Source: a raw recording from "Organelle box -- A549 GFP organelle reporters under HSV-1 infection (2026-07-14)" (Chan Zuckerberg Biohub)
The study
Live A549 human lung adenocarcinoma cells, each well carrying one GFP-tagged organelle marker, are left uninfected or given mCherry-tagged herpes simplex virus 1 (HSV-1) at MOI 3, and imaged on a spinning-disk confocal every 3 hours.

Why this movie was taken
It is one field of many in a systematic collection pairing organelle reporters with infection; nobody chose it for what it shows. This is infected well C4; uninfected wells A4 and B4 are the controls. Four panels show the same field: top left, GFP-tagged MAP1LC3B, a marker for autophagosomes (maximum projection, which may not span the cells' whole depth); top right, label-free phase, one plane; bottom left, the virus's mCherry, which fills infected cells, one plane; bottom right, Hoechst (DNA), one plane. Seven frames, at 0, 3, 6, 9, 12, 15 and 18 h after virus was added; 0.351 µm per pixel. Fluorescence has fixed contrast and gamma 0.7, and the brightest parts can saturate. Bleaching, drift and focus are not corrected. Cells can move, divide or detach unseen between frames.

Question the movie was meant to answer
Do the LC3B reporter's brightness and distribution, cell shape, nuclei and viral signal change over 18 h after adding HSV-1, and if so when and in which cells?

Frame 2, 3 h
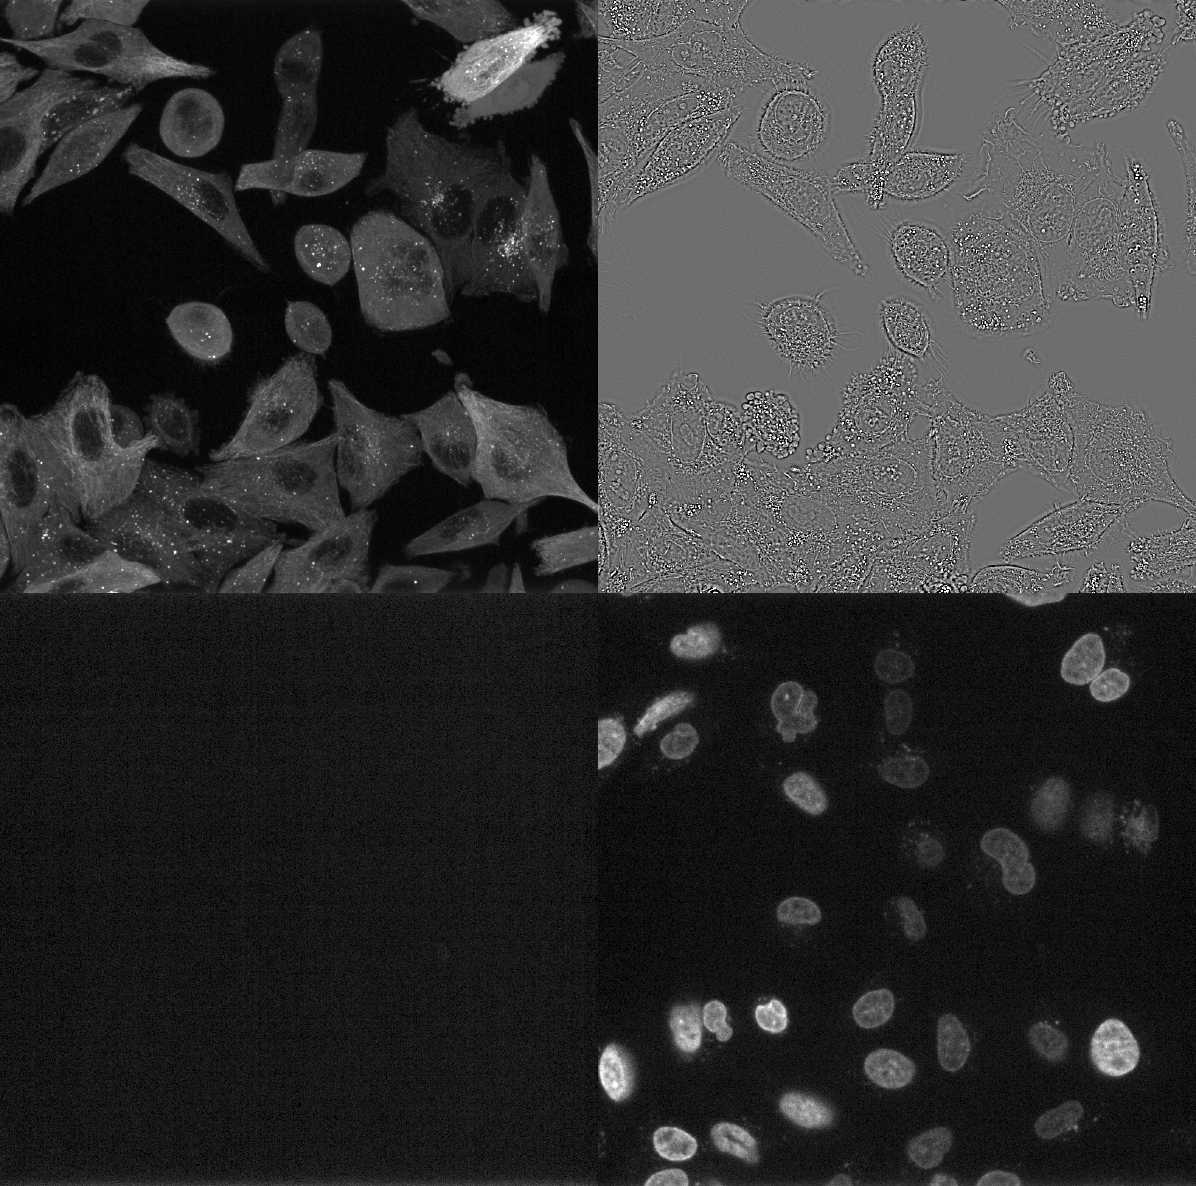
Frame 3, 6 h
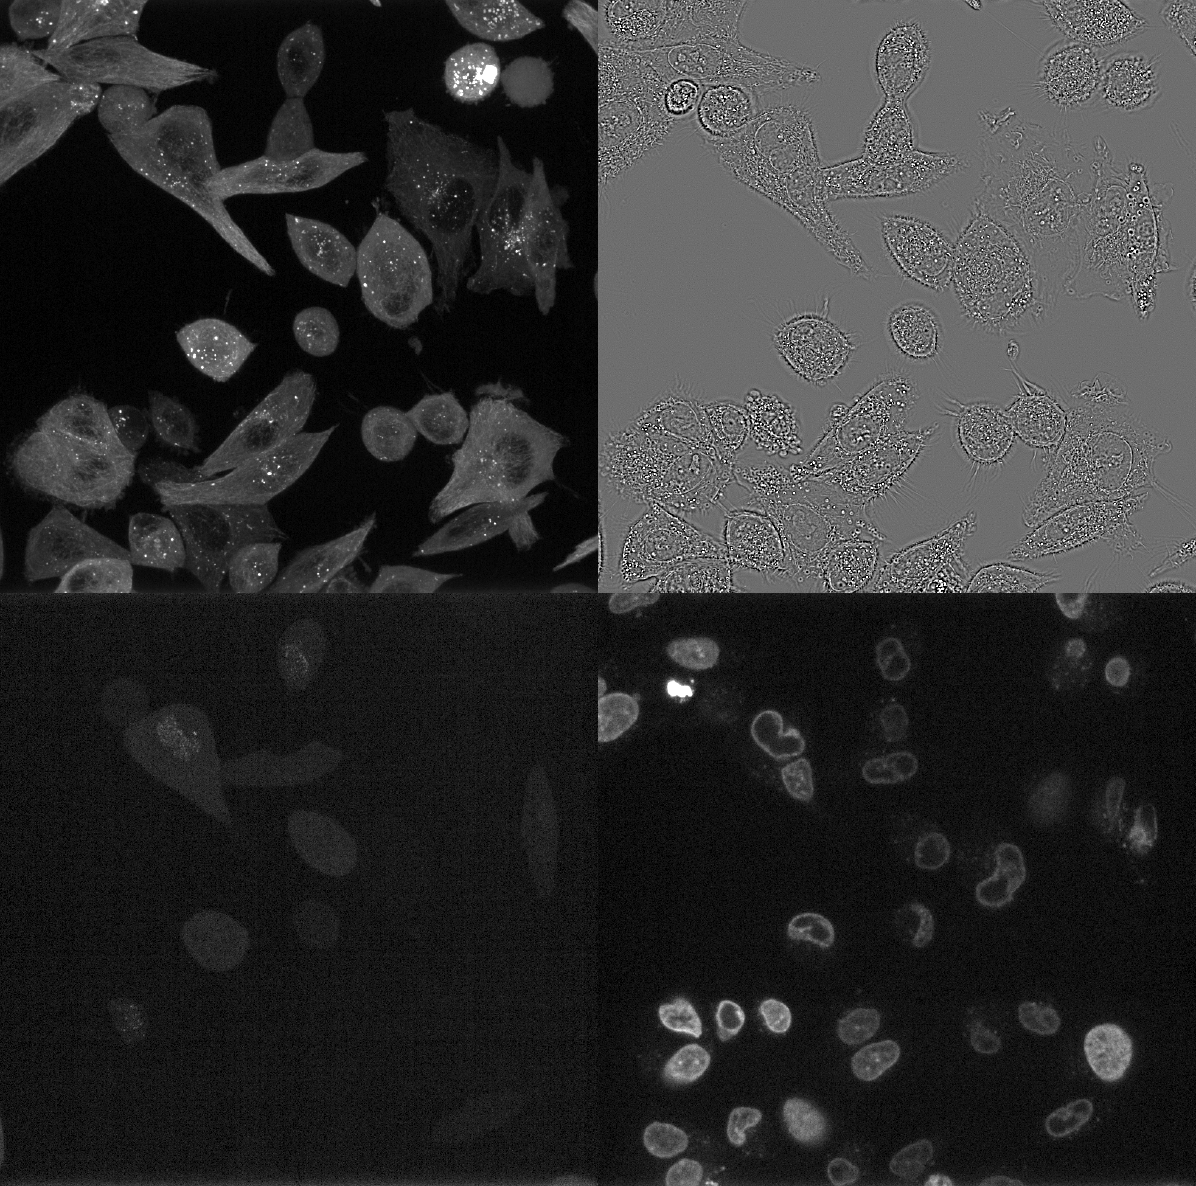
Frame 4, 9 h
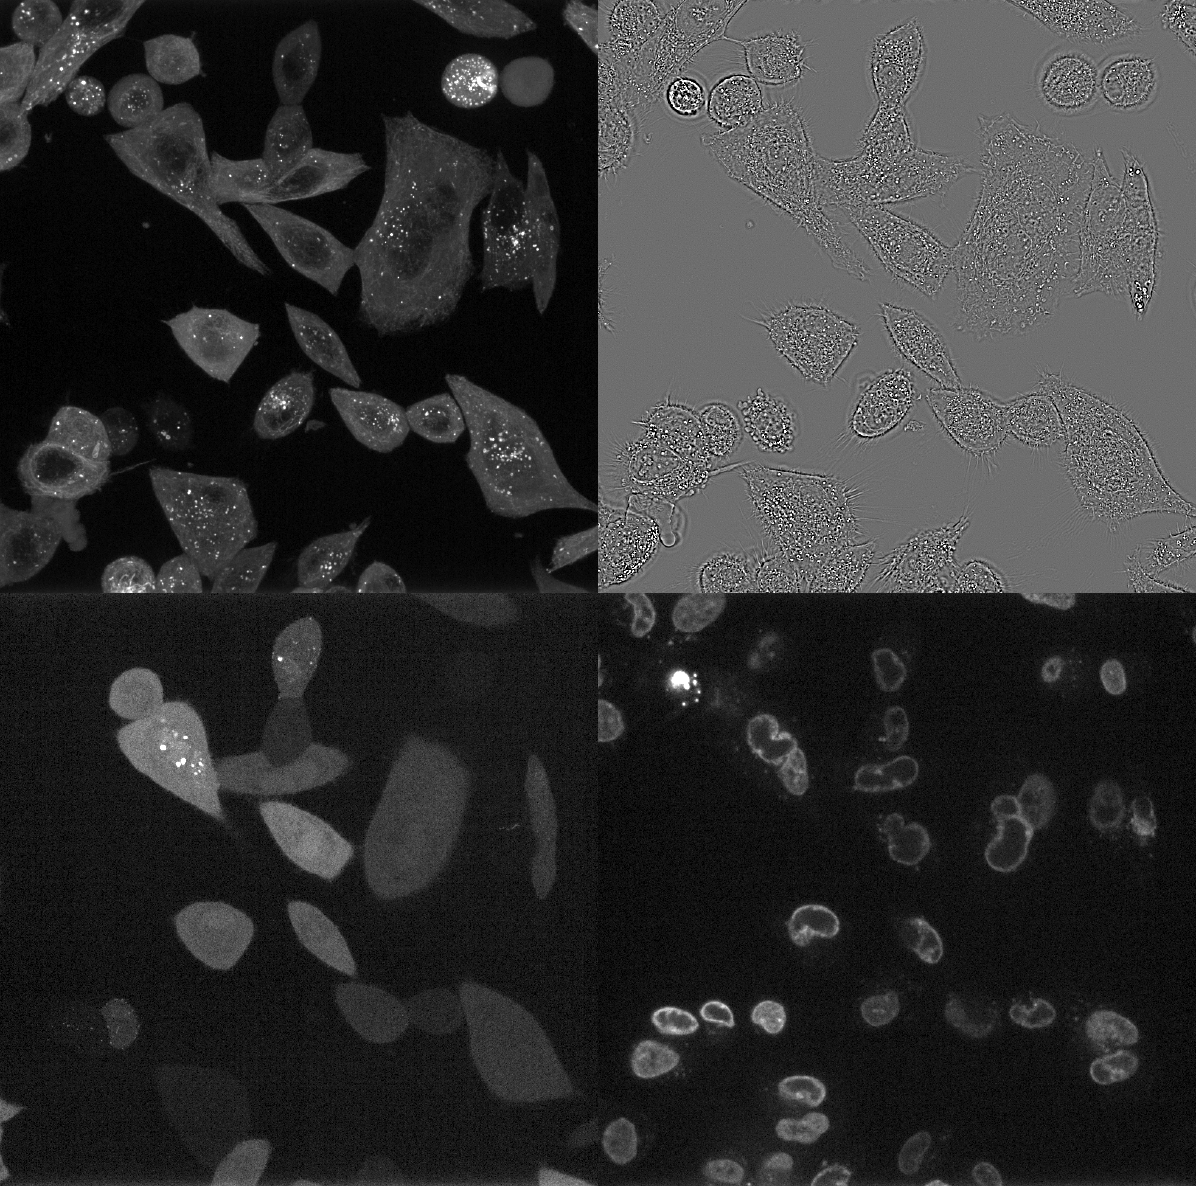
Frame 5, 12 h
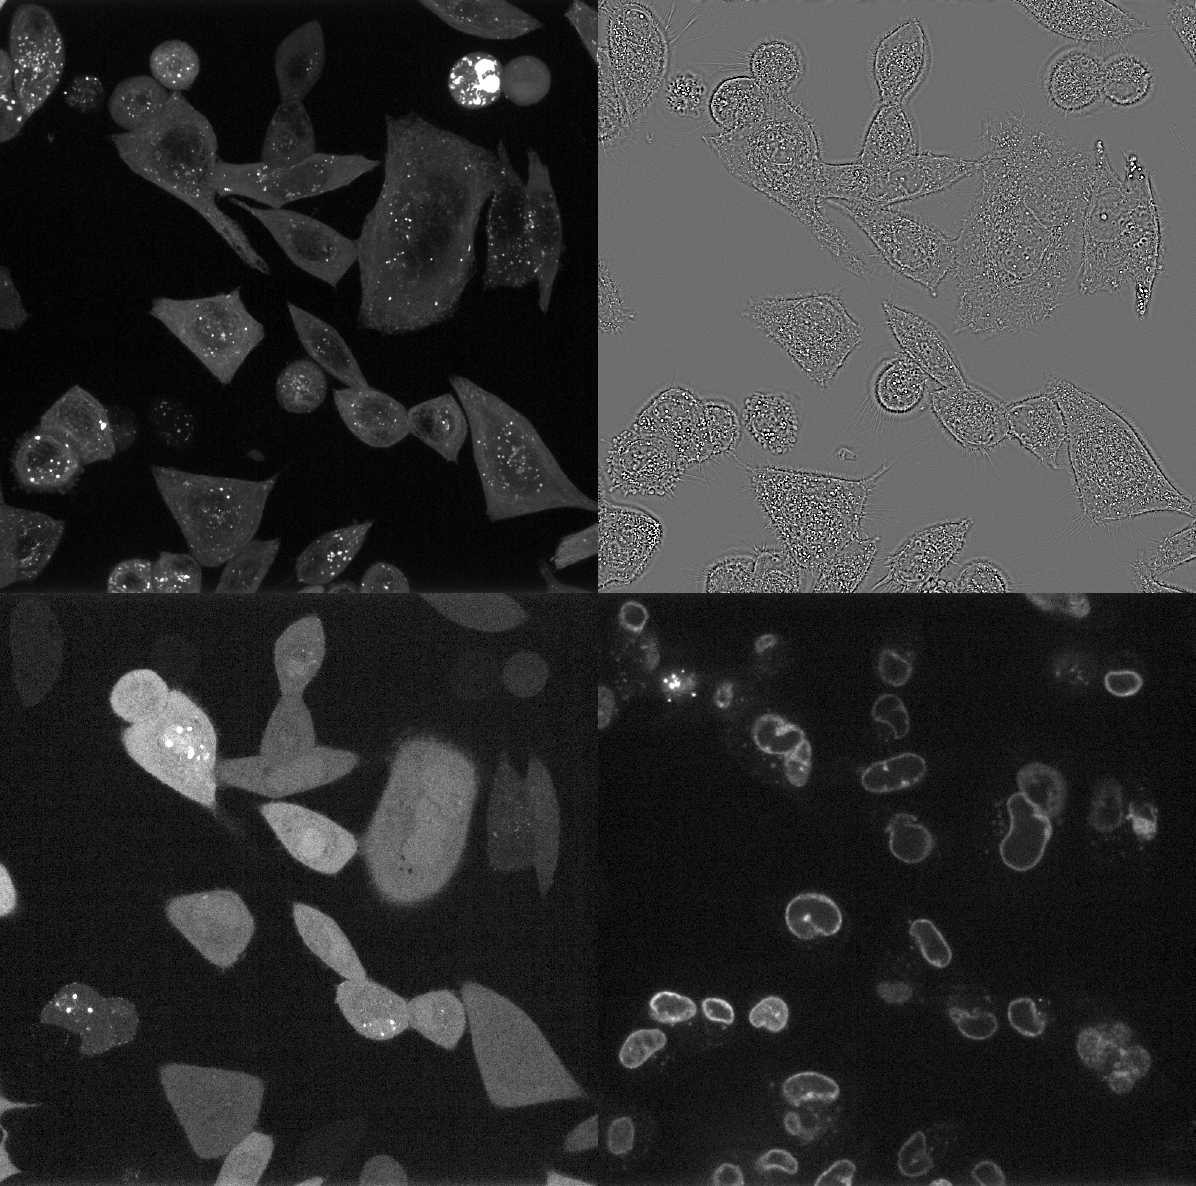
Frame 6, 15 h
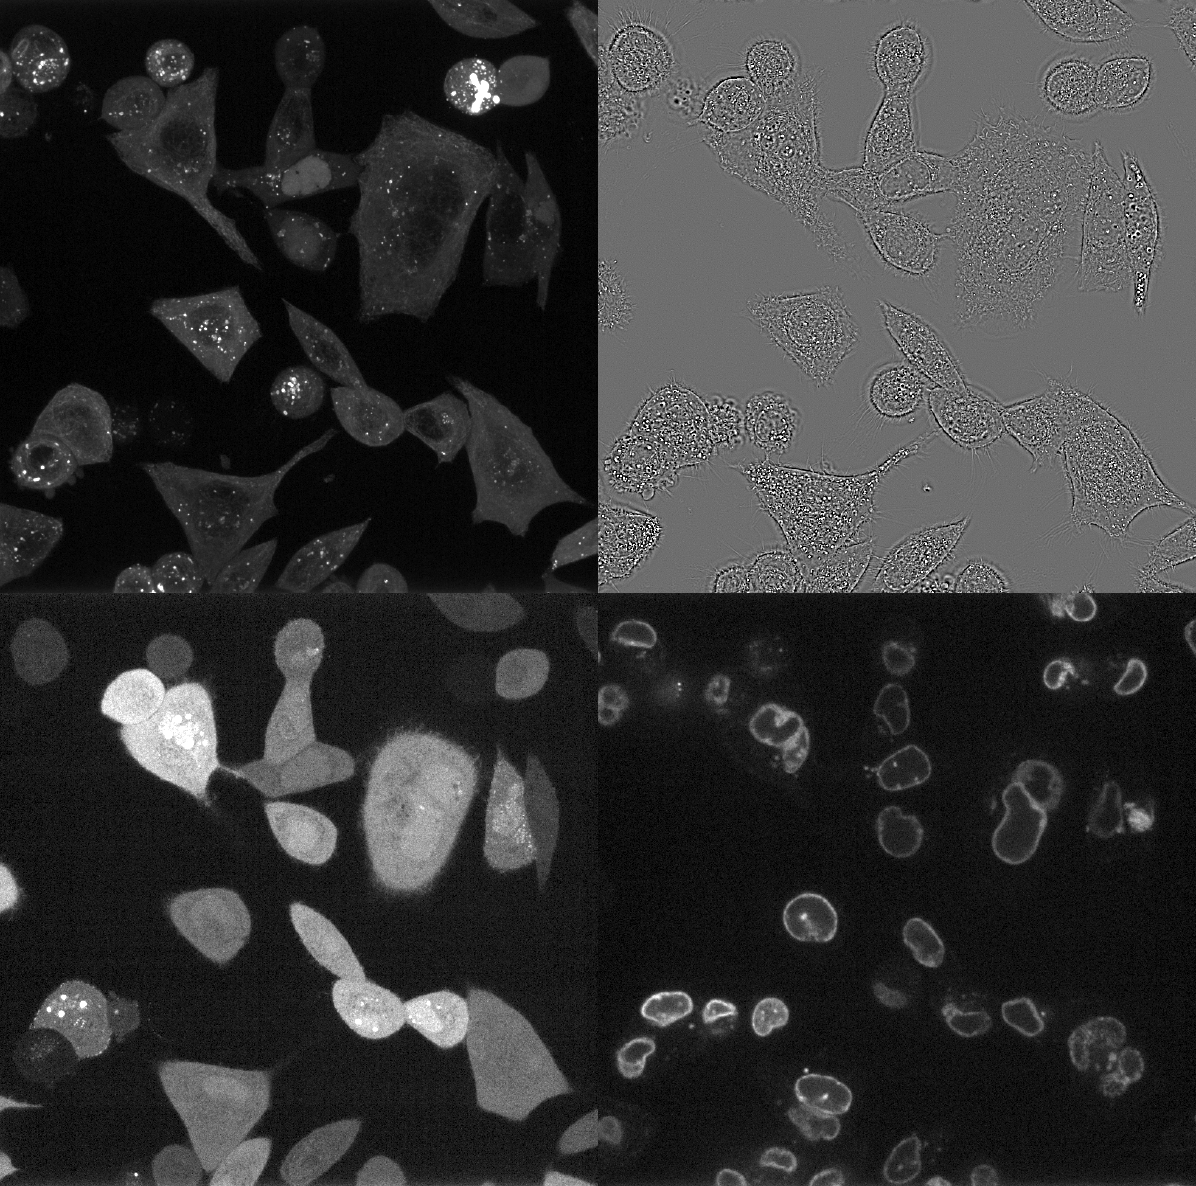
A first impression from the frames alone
An uninfected-looking cell turns evenly mCherry-positive as an infected neighbour disappears and it gains a second nucleus. Seen: the large cell has no mCherry at 6 h. At 9 h it is evenly positive and contains an additional hollow nucleus, while the infected spindle cell is gone as a separate cell. By 12 h the nuclei form a multilobed cluster inside the same outline. Established: HSV-1 gB, gD and gH/gL can fuse cells. Inference: infection passed by cell fusion, giving the recipient viral product, and possibly a replicating nucleus, without the usual entry lag. If so, apparent late starters include cells infected by cytoplasmic merger.

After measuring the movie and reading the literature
Neighbouring cells appear to merge during herpes infection
In a few herpes-infected lung cells filmed every three hours, two neighbours became one evenly marked cell with two nuclei (four likely mergers in two of four infected fields, none noticed in two uninfected fields), and in two of the four one partner clearly carried the virus marker beforehand while the other did not.

The tests that would prove fusion, two dyes, z-stacks and a fusion block, cannot be run on these movies. What can be checked supports merger, less firmly for the lead's own pair than for another beside it.

The observation holds. At 6 h a large cell without viral mCherry (0.44, noise 1.1) lies against a positive spindle cell (11.9). At 9 h there is one outline, two nuclei and level mCherry, and the spindle is gone. A second pair in this field does the same in the same interval, and two more pairs merge between 3 and 6 h in another well. That is four likely mergers in two of four infected fields; none was noticed in two uninfected fields.

In the merged cells mCherry at opposite ends differs by 1.00-1.13 in seven of eight readings and 1.32 in one. Eleven touching pairs with a visible border differ by 1.58 or more. Those pairs were picked because the border was visible.

Diffuse GFP offers a mixing test. It is decisive in one of four events: pair B's bright and dim parents (167 and 68) gave 102, both shifts outside the range of five unfused cells. Pair A matched its prediction, but its recipient barely changed, so a donor that simply left would look the same; its GFP is also uneven, and its GFP total and Hoechst total fell. One D4_4 event was brighter than either parent; the other fits roughly. GFP is a maximum projection, and shape change alone can alter it. Hoechst and mCherry are single planes and miss what lies above or below; three-hour gaps hide the act. A's second nucleus could be a lobe of the first. I give fusion about 78% for A and 92% for B.

The mechanism is untested. Viral glycoproteins are the known cause of such fusion, but nothing here blocks them, and the strain is not stated. A positive donor meeting a negative recipient is shown in two of four events.

The claim that fusion spares the recipient the entry lag is not supported. By 9 h the recipients had passed all eight unfused negative cells, but two of those eight rose from 1.6 to 59.5 and from 5.3 to 66.7 in the next interval with no merger seen. At MOI 3 the recipients may have been infected already.

The nearest paper opened, PMC5962101, calls fusion rare in HSV-1 infection and reports that a syncytial gB mutant favours uninfected neighbours. What remains new is a description of four early events in untreated A549 cells. It is a practical caution: nuclear counts and cell areas in these wells may include merged cells.

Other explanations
1. Donor leaves unseen and the recipient, infected on its own, turns positive while its nucleus becomes lobed: about 17% for pair A, under 5% for B. For A: lobing is visible by 12 h, total Hoechst fell, GFP hardly changed in the recipient, and unfused cells can jump 0 to 60 in 3 h. Against: a donor-like hollow nucleus appears at 9 h just as the spindle vanishes, and three similar events exist. 
2. Overlap or engulfment without mixing: about 5%. Against: mCherry evenness 1.00-1.13 in 7 of 8 readings, against 1.58 or more at visible borders. For: one reading of 1.32, and A's uneven GFP. 
3. Division or an existing binucleate cell: under 2%; each parent has its own nucleus beforehand. 
4. Fusion unrelated to virus: about 5%; 0 of 2 uninfected fields by eye is a small control, and 2 of 4 infected fields also show none clearly. 
5. A's 12 h cluster: nuclear lobing, more fusion or focus; cannot be separated.

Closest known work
PMC5962101 (opened in passages) is nearest. It says cell fusion rarely occurs in HSV-1 infections, that a syncytial gB mutant prefers to fuse with adjacent uninfected cells, and that wild type fuses massively with salubrinal. Same: fusion of infected with uninfected cells. Differs: the passages read give population fusion ratios and stained counts at 12-24 h under drug or mutation; here, single untreated A549 events with parents followed. What is left as new is only that description, in four events. 
PMC10892784 (opened): four glycoproteins suffice for fusion; ANG strain syncytial. 
PMC8472851 (opened): review stating spread from infected to uninfected cells by virus-induced fusion, the lead's idea in general form. 
PMC5671993 (opened by keyword): onset of HSV-1 gene expression differs by more than 3 h between cells, an ordinary reason for late starters. 
PMC5676043 (opened by keyword): single-cell HSV-1 time-lapse; no cell-fusion passage found with the words tried. 
PMC12499918 (abstract only): HSV-1 rapidly evolves syncytial phenotypes in Vero culture.

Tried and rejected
GFP watershed split and joined cells wrongly; hand outlines used instead. A global rim/centre Hoechst ratio did not separate infected from uninfected movies. A local shell/core ratio joined touching nuclei in merged cells, so it cannot date the recipient's infection. The claim that fusion shortens the lag was dropped: a check shows unfused cells rising from 1.6 to 59.5 and 5.3 to 66.7 in 3 h. Donor total to merged total rose 22-fold (A) and 46-fold (B) against 5.7 to 40-fold in unfused cells, so most mCherry was made after 6 h; this does not show which nucleus made it. Two D4_4 touching pairs become more alike in mCherry (132 and 4 to 307 and 247; 39 and 137 to 467 and 562) without reaching equality; not counted, and they show that neighbours can converge without clear merger.

